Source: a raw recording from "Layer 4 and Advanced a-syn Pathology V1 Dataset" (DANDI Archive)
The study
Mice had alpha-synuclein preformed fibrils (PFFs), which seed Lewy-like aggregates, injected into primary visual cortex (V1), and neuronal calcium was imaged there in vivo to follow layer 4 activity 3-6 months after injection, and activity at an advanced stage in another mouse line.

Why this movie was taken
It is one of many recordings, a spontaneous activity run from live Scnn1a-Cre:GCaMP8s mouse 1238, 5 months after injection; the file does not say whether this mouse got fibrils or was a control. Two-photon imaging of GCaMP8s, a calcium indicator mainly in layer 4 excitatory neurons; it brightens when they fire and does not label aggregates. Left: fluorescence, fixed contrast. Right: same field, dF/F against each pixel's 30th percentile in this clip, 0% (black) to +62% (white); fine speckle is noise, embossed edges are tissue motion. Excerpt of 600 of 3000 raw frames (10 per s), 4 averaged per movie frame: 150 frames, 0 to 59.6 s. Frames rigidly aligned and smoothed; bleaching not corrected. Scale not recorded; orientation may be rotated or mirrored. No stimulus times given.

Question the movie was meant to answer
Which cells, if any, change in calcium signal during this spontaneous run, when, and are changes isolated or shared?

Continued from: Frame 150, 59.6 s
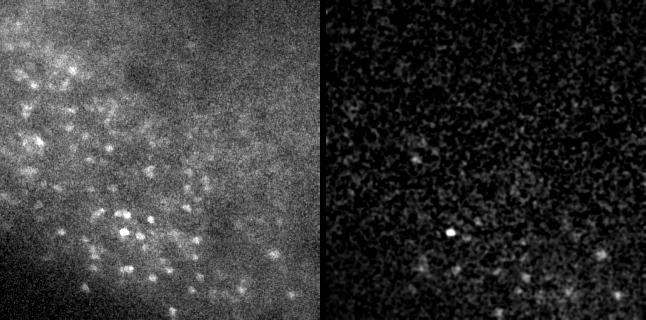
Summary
Layer 4 excitatory neurons of visual cortex normally amplify thalamic input through recurrent excitation, under local inhibition. GCaMP8s reports their firing as calcium rises. Without timed stimuli, this circuit was mostly quiet, and small, changing sets of cells were active. Staggered single-cell activity (0-2.8 s) gave way to a loosely shared lower-band episode led by one neuron (6-12.4 s) and a joint rise of three neighbours (13.2 s), which subsided by 14.8 s. Weak, scattered activity ran until about 22 s, then near silence until 26 s. Firing then moved between separated cells, with brief loose groups at 32.4-32.8 and 36.0 s. An upper-band neuron stayed raised from 30.4 s until about 38 s, and a mid-band neuron from 37.2 s, tapering by about 50 s. From 44.4 s shared activity grew, with two partly different lower-cluster sets at 44.8-48 s, and was widest at 48.8-50.0 s, when about a dozen cells were raised. It thinned by 53 s, a mixed group rose at 54.4 s, and one lower-cluster neuron dominated by 59.6 s. Runs this long probably mean repeated spiking. In mouse visual cortex GCaMP8s decays more slowly than the other indicators compared with it, whose median half-decay was about 0.1 s [PMC10060165], but single bursts should still fade well before several seconds. Common input, recurrent excitation and cell-specific drive could all contribute.

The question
Partly answered. Individual neurons clearly change: the upper-band cell at 31.2 s, the mid-band cell at 37.6-44.0 s and the lower-cluster cell at 58.4-59.6 s stand out while most neighbours stay near baseline, and their signals survive background lows. Three different isolated neurons near the field's margin were active at different times: one at 0-2 s, again at 36-38 s and from 54.4 s; one during 7-12 s; and one at 16 s and from 40 s. Changes are often isolated and sometimes shared among several cells (8.0-11.2, 32.4-32.8, 44.8-50.0 and 54.4 s). About a dozen of the 76 cells that ever rose more than 20% above their surroundings did so together at 48.8-50.0 s. That slightly exceeds what shuffled timing predicts, but not when only stronger rises are counted, so coordination is suggestive and no population-wide burst is secure. With treatment unknown, nothing here can be attributed to alpha-synuclein.

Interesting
1. Single neurons stay raised for over six seconds while most neighbours are quiet (30.4-36.8 s; from 37.2 s). This could mean persistent spiking from strong private input or high excitability, or slow calcium clearance. The elevations are secure, their cause is not. Cell-attached recording during imaging would separate them.

2. Close lower-cluster neighbours overlap, then one fades as the other grows (57.2-59.6 s), and active sets partly alternate (44.8-48.0 s) before merging at 48.8-50.0 s. Local inhibition or adaptation could do this, but so could independent inputs. My confidence is low. Correlations against distance, compared with time-shuffled traces over the full recording, then silencing of local interneurons, would test it.

3. Field-wide signal rises and falls by several percent within 0.4 s, often without matching somatic firing (16.0, 18.4 s), and stays higher from about 41 to 53 s, while shared activity grows. Resting somata tend to brighten with it and keep their arrangement, so movement into another plane is not the likely main cause, though small plane changes remain possible. Shared neuropil input and changing light level cannot be separated here. A sideways tissue displacement from 52.8 s, just before the 54.4 s group, may mark a movement of the animal. Pupil and running records, with a calcium-independent structural marker imaged alongside, could distinguish these.

